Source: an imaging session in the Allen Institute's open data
# A still picture in mouse visual cortex: held, remembered in negative, and chopped at 4 Hz

A picture that does not move ought to be a dull thing for visual cortex. In this mouse, which faced motionless stripes for an hour, average activity did rise for only about a second after the stripes changed. Beneath that average, three things went on. About one neuron in eight kept reporting the picture, usually down to which stripes were light and which dark, for as long as it stayed up. When the picture left, the same population carried a faint negative of it for most of a minute, like an afterimage. And when the mouse sat still before the stripes, the circuit kept dropping into a 3.8 Hz rhythm that weakened the picture without erasing it.

## The circuit and the experiment

Primary visual cortex (V1) receives the retina's signals through the thalamus. They arrive mainly in layer 4 and the lower part of layer 3, then pass up to the rest of layers 2 and 3. Many V1 neurons prefer edges of one orientation. The classical "simple" cells also care about polarity: they need light in one place and dark in another, and swapping the two shuts them off.

The mouse was a six-month-old male whose neurons, excitatory and inhibitory alike, made the calcium indicator jGCaMP8s, confined to the cell body. A two-photon microscope followed 3,870 neurons in a column of V1 400 µm wide, at eight depths from 59 to 337 µm, 9.5 times a second. Activity is given as percent change in fluorescence (ΔF/F). A constant background makes these percentages small, so their ratios matter more than their size.

The mouse was at an early stage of learning to detect visual changes (the task is described by Groblewski and colleagues, 2020). A grating of black and white bars filled the screen and switched between vertical and horizontal with no blank in between. A lick within about a second of a switch earned water. By the published protocol, each orientation came in two polarities, here called A and B, each the photographic negative of the other. There were 338 showings, typically 8.6 s long and at most 61 s; a few were spoiled, probably by stray light. Five minutes of grey screen came before and after, and a short repeated film ended the session. The mouse shuffled on its wheel but hardly ran. Its eyes were not measured in the data used here.

## 1. One neuron in eight holds the picture

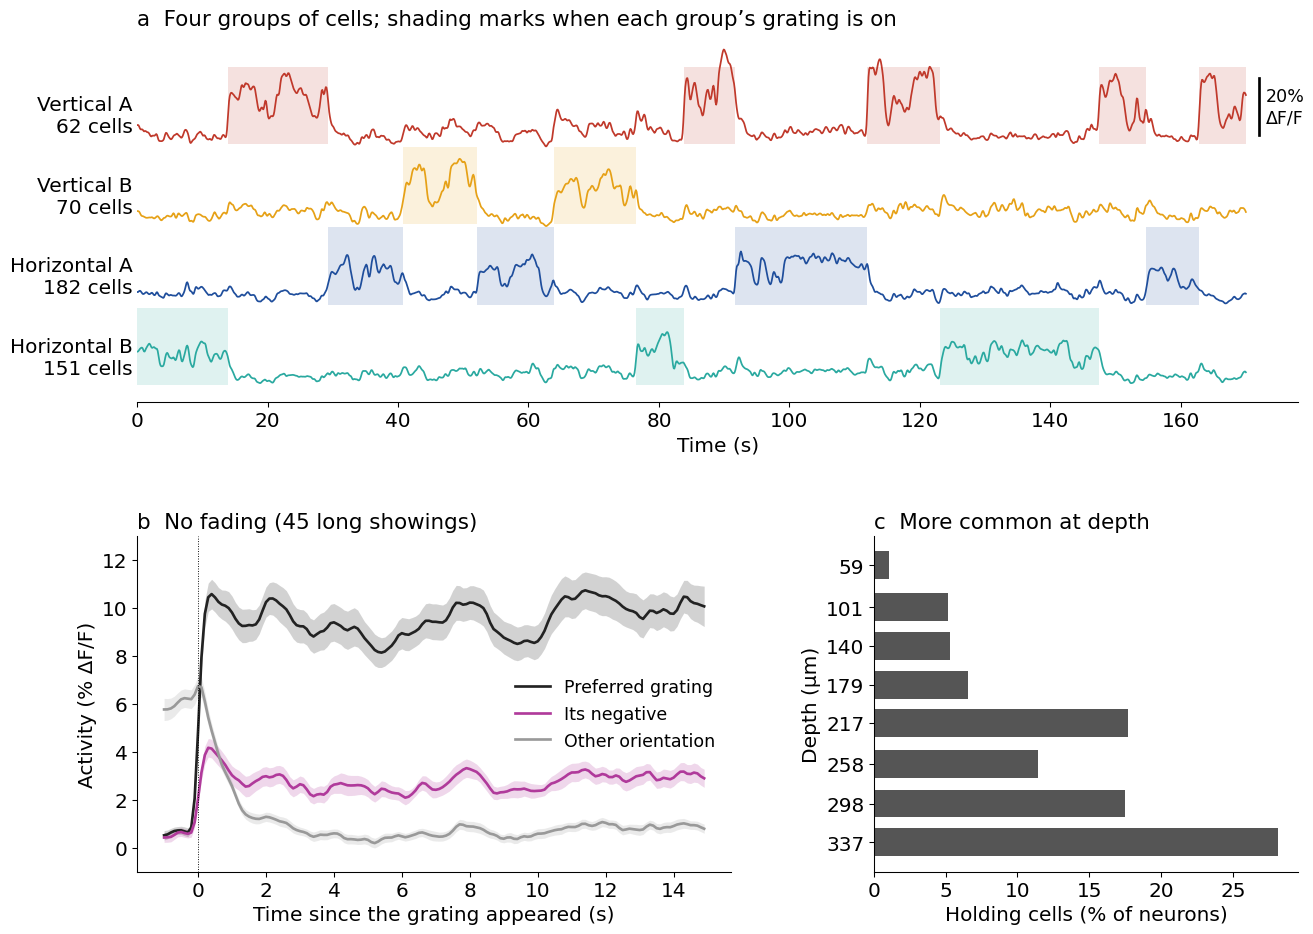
Each switch excited about a third of the neurons, and average activity was back at its previous level within 1.3 s. But 465 neurons (12%) stayed strongly selective. Two to four and a half seconds after a switch, the identity of the grating still explained over a quarter of their variation from trial to trial, against 3% or less with shuffled labels. I will call them holding cells. The cutoff is a convenience, since most other neurons carried a weaker version of the same signal.

Holding cells can be sorted into four groups by preferred grating (panel a). On trials not used to choose them, the median cell gave only 12% as much response to the negative of its preferred grating as to the grating itself. Most therefore behave like simple cells, although one in five gave over half, and the average in panel b is less strict. Horizontal bars claimed 333 holding cells and vertical bars 132. The horizontal cells were also stricter about polarity, with 7% of their response left for the negative, against 35% in vertical cells. The two vertical groups even traded places in 24 of 167 showings, often in runs, while the horizontal groups never did. Mice move their eyes mostly sideways, which would slide vertical bars across a receptive field while leaving horizontal ones in place. That is a plausible but untested reason for the difference.

The held response barely adapted (panel b). In the 45 showings longer than 15 s, activity at 10–15 s was 108% of that at 1–5 s (95% interval, 94–122%). Long showings tended to be ones the mouse prolonged by licking, but the response also held in moments when it was still. Only the five showings longer than 30 s hinted at fading, ending at 62–99% of their early level. From two seconds after a switch onward, a single imaging frame of the population identified the grating 95% of the time, where guessing would give about 25%.

The likely source is sustained input from the light-sensitive and dark-sensitive channels of the retina and thalamus, perhaps refreshed by small eye movements. The cortex does not seem to sustain the activity by itself, because it collapsed within a second or two of the grating's removal.

## 2. Holding cells are commoner at depth and mostly intermingled

Holding cells made up 6% of neurons at 101–179 µm and 18% at 217–337 µm, reaching 28% in the deepest plane (panel c above). Only one of the 97 cells at 59 µm qualified. The gradient survived removal of the glow from surrounding tissue. It also held among cells of the same middling brightness (6% against 17%), though it was doubtful among the very brightest, which included few upper cells. Nor was it peculiar to still pictures: 53% of the deeper neurons followed the film reliably from one repeat to the next, against 21% of the upper ones.

Cell bodies were small and crowded at 217–258 µm, as in the thalamic input layer, and larger at 337 µm, which may already be the top of layer 5; the layers were not confirmed. The upper layers did not lose the picture. With far fewer holding cells, single frames from 101–179 µm still identified the grating about 90% of the time, against 94% for the deeper planes.

Sideways, there was little order. Holding cells within 50 µm of each other shared an orientation 58% of the time, against 59% by chance. The clearest exception appeared at 217–258 µm, where horizontal cells favoured polarity A in one half of the field (66%) and less so in the other (40%). This tilt was missing from the top and bottom planes. It may be the bars themselves, laid out on the cortical map of visual space, but I noticed it after the fact and it needs repeating.

## 3. A vanished grating lingers as its negative

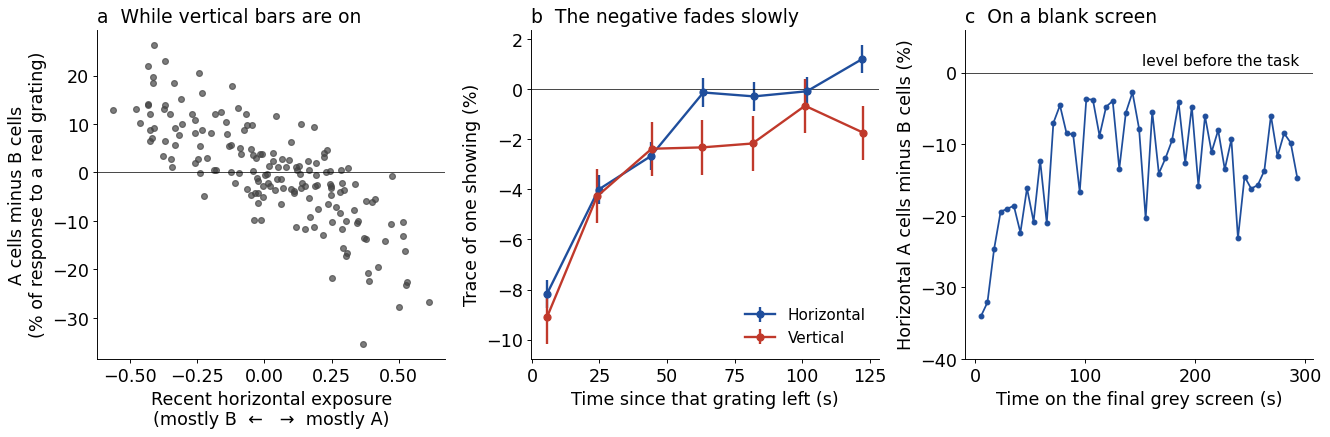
While vertical bars were on the screen, the two horizontal groups should have had nothing to report. In fact the balance between them tracked which horizontal grating the mouse had lately seen, with the sign reversed. After a run of A, the B cells were the more active, and after a run of B, the A cells were. Across 167 vertical showings, recent exposure predicted this balance with a correlation of −0.84 (panel a). The vertical groups did the same during horizontal showings (−0.71). Sliding the stimulus sequence out of register never gave a correlation stronger than 0.28 in either direction. The reversal appeared in 82% of individual holding cells, in both halves of the hour, and in fluorescence with no baseline correction. Movement did not account for it.

The trace was small but long-lived (panel b). One showing left a negative worth 8–9% of the response to a real grating 6 s later. About 4% remained after 25 s and 2–3% after 44 s, by which time several other gratings had come and gone. Successive showings added up, with a time constant of about 25 s for horizontal bars and 35 s for vertical ones.

Tired neurons would be the simplest explanation, and may be part of it. Vertical cells mainly fell after exposure to their preferred grating, as fatigue predicts. Horizontal cells mainly rose after exposure to their negative, which had scarcely driven them, suggesting that something that feeds them had adapted. The two effects are only roughly separable here.

The end of the task gave a view on a blank screen (panel c). The last two minutes happened to contain 44 s of horizontal A and only 10 s of horizontal B. When the screen went grey, the B cells led by 33% of a real response, and this sank to about 10% over the next minute or so. This single event had the expected sign but is weak evidence. It was over three times larger than the trial-by-trial rule predicts and never returned to zero, and the vertical groups, with no bias predicted, briefly swung as far on the same grey screen.

In primates, retinal ganglion cells slowly subtract a steady stimulus and rebound when it is removed, which supplies a signal for afterimages (Zaidi, 2012). My guess is that V1 here inherits such a retinal afterimage. One fact sits awkwardly with this. The same subtraction should trim the held response by about a tenth within 15 s, and no such decline appeared, so something may compensate for it. A ghost image on the monitor cannot be excluded either, and nothing here shows that the mouse perceived an afterimage.

## 4. Stillness in front of a grating brings a 3.8 Hz rhythm

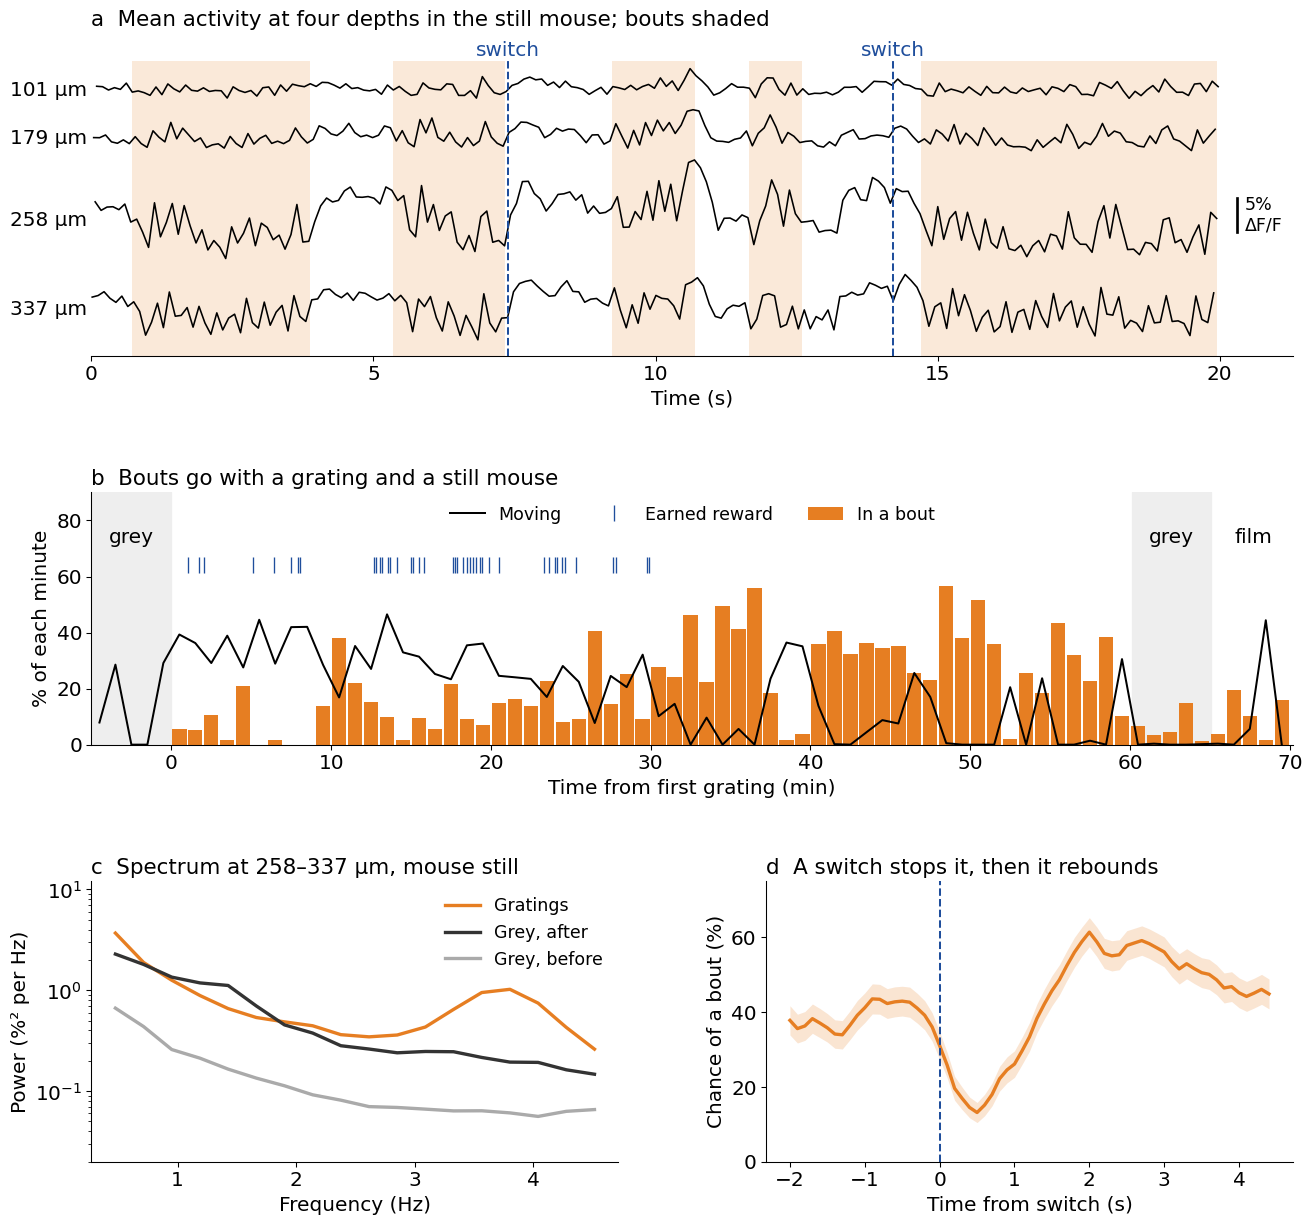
During the hour of gratings, the population broke into rhythmic beating 455 times (panel a). A typical bout lasted 1.5 s and the longest 6.6 s. The frequency was strikingly fixed, with most bouts between 3.6 and 3.9 Hz. Bouts filled 22% of the hour, or 12–31% with stricter or looser definitions.

All depths beat together, to within about 25 ms. Relative to each cell's brightness, the beat was twice as large in the deeper planes as in the upper ones. Bouts were also times of low activity. At 258–337 µm the mean level fell from 3.1% to 0.6% ΔF/F, below its level on a grey screen. The circuit thus alternated between steady firing and a quieter state punctuated by synchronous pulses.

Two conditions favoured the rhythm (panels b and c). The first was stillness. Bouts occupied 1% of the time when the wheel was moving and 35% when the mouse neither moved nor licked. They built up after each movement, from 7% of the first second to 40% once five seconds had passed. The second was a grating on the screen. In the still mouse, bouts took up none of the first grey period, 5% of the last and 12% of the film, and none of these had a spectral peak near 4 Hz. Late in the session, vertical A drew bouts for 50% of still time, and the other three gratings for 28–37%. Fresh gratings drew the most: in the settled mouse, bouts filled 55% of the time 2–4 s after a switch but 28% beyond 12 s.

Shaking of the brain is an unlikely cause. It would brighten some cells and dim others, whereas over 99% of cells rose and fell together. Part of that common signal is glow from surrounding tissue, but the beat survived its subtraction at about 40% of its size. The planes were sampled at staggered moments, and their timing confirms 3.8 Hz as the true frequency and not a faster one in disguise.

Electrical recordings in awake mice have found a visually evoked 3–5 Hz oscillation that makes V1 neurons less responsive (Einstein and colleagues, 2017). It has been tied to the loop between thalamus and cortex and likened to the human alpha rhythm (Nestvogel and McCormick, 2022). This is very probably the same phenomenon. Familiar stimuli promote similar oscillations (Kissinger and colleagues, 2018), so one might expect growth over the hour. Bouts did rise from 13% of the first half-hour to 31% of the second, but longer spells of stillness explain that. At 5–20 s after a movement, the figures were 41% early and 32% late.

## 5. The beat keeps orientation and blurs polarity

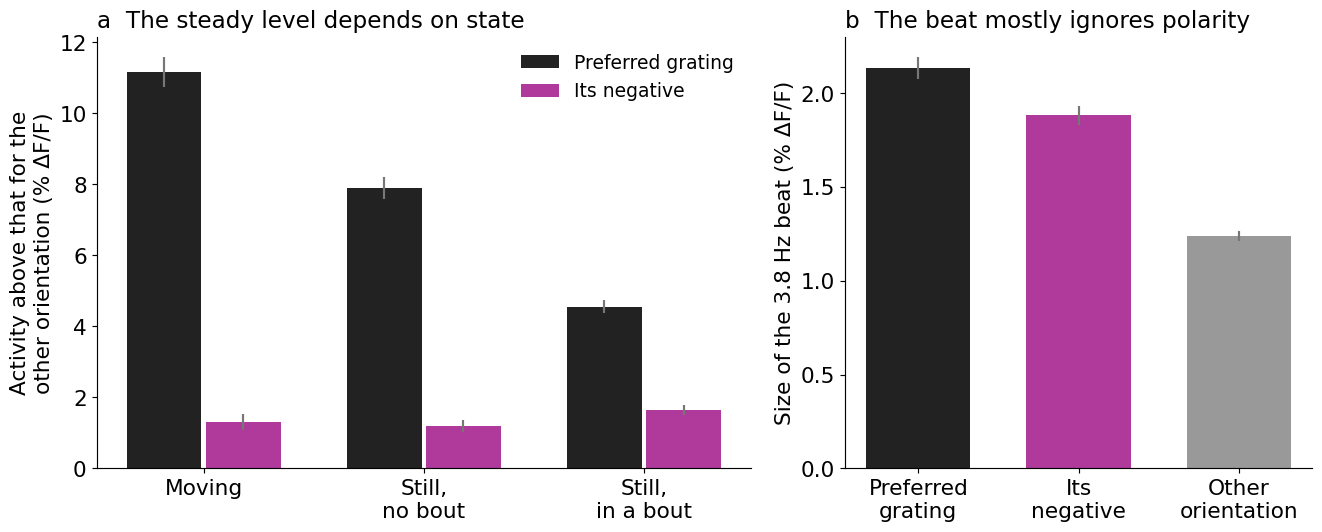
The strength of the held picture followed the state of the circuit (panel a). A holding cell's preferred grating raised its activity, relative to the other orientation, by 11.2% ΔF/F during movement, 7.9% during stillness and 4.6% during a bout. The same image therefore produced signals that differed nearly two and a half times in size. Enough survived for single frames within bouts to identify the grating 91% of the time.

The pulses were less selective than the steady activity (panel b). A cell's beat measured 2.1% ΔF/F with its preferred grating and 1.2% with the other orientation, while the beat in the surrounding tissue hardly changed. The surprise was the negative grating, which produced a beat of 1.9%. Measured from the level for the other orientation, the negative was only 15% as effective as the preferred grating at driving steady activity between bouts, and 36% within them. At driving the beat it was 72% as effective (95% interval, 66–78%). The shift appeared for both orientations and in upper and deeper cells. Even so, the pattern of beats across cells still gave away polarity in 80–90% of showings with bouts.

A possible mechanism lies in the thalamus. Its relay cells are known to fire rebound bursts after being hyperpolarised. A negative grating should hyperpolarise exactly those relay cells that the preferred grating excites. If the rhythm turns that suppression into bursts, a cortical cell would receive pulses from its own inputs under either polarity. This is a guess, and excitation among cortical cells of like orientation could do something similar.

## 6. The mouse gave up, but the cortex did not

For the first half-hour the mouse caught 42 of 139 switches (30%), typically in 0.64 s. Its spontaneous licking would have caught about 12%. It then missed all of the next 170, despite occasional free drops of water.

V1 showed no matching failure. Holding cells answered a switch with 10.5% ΔF/F on hits, 9.1% on early misses and 9.7% after the mouse had quit, differences within the noise. Their held response fell by about a tenth from the first quarter-hour to the last, and that loss disappeared when bouts and movement were set aside. A readout fitted to the first quarter-hour still named the grating in 87% of frames in the last.

It is tempting to blame the misses on the rhythm. While it was working, however, the mouse caught 8 of 29 switches that arrived during a bout (28%) and 31 of 105 that did not (30%), though so few trials could hide a halving. In the still mouse, holding cells reached the same response, 8.5% ΔF/F, in either case. The reason seems to be that a new picture first breaks the rhythm and only then provokes it (panel d of the rhythm figure). The chance of a bout fell from 39% before a switch to 13% half a second after it, then rose to 61% at two seconds. The decision to stop working probably arose outside this patch of V1.

## 7. The four groups leave a faint mark on activity with no stimulus

On the grey screen before the task, neurons were only weakly correlated, although imaging noise dilutes such figures. Over thirds of a second, correlations within a plane fell gently with distance, from 0.031 for neighbours to 0.019 for cells over 300 µm apart. Holding cells that would later prefer the same grating were already slightly more correlated (0.016) than cells preferring different orientations (0.012). The excess was far outside the range of shuffles and remained after removing fluctuations shared by whole planes. Cells with the same orientation but opposite polarity showed no excess (0.012).

Partners at rest thus shared a polarity as well as an orientation, as expected if they draw on the same thalamic inputs or connect preferentially to each other. The same ordering held after the task, with a slight added link between opposite polarities. By then the deep planes were more synchronous overall, with correlations of 0.05–0.06 against 0.015–0.03 before. That could reflect drowsiness as easily as any effect of the gratings.

## What to take from one mouse

In this animal, a V1 neuron's activity in front of an unchanging picture depended on the light and dark now on the screen, on the light and dark of the past minute, and on whether the circuit was firing steadily or beating. Those three influences were measured here. Their assignment to retina and thalamus rests on other work and on inference, since neither structure was recorded, and a single session cannot show whether learning changes any of them.

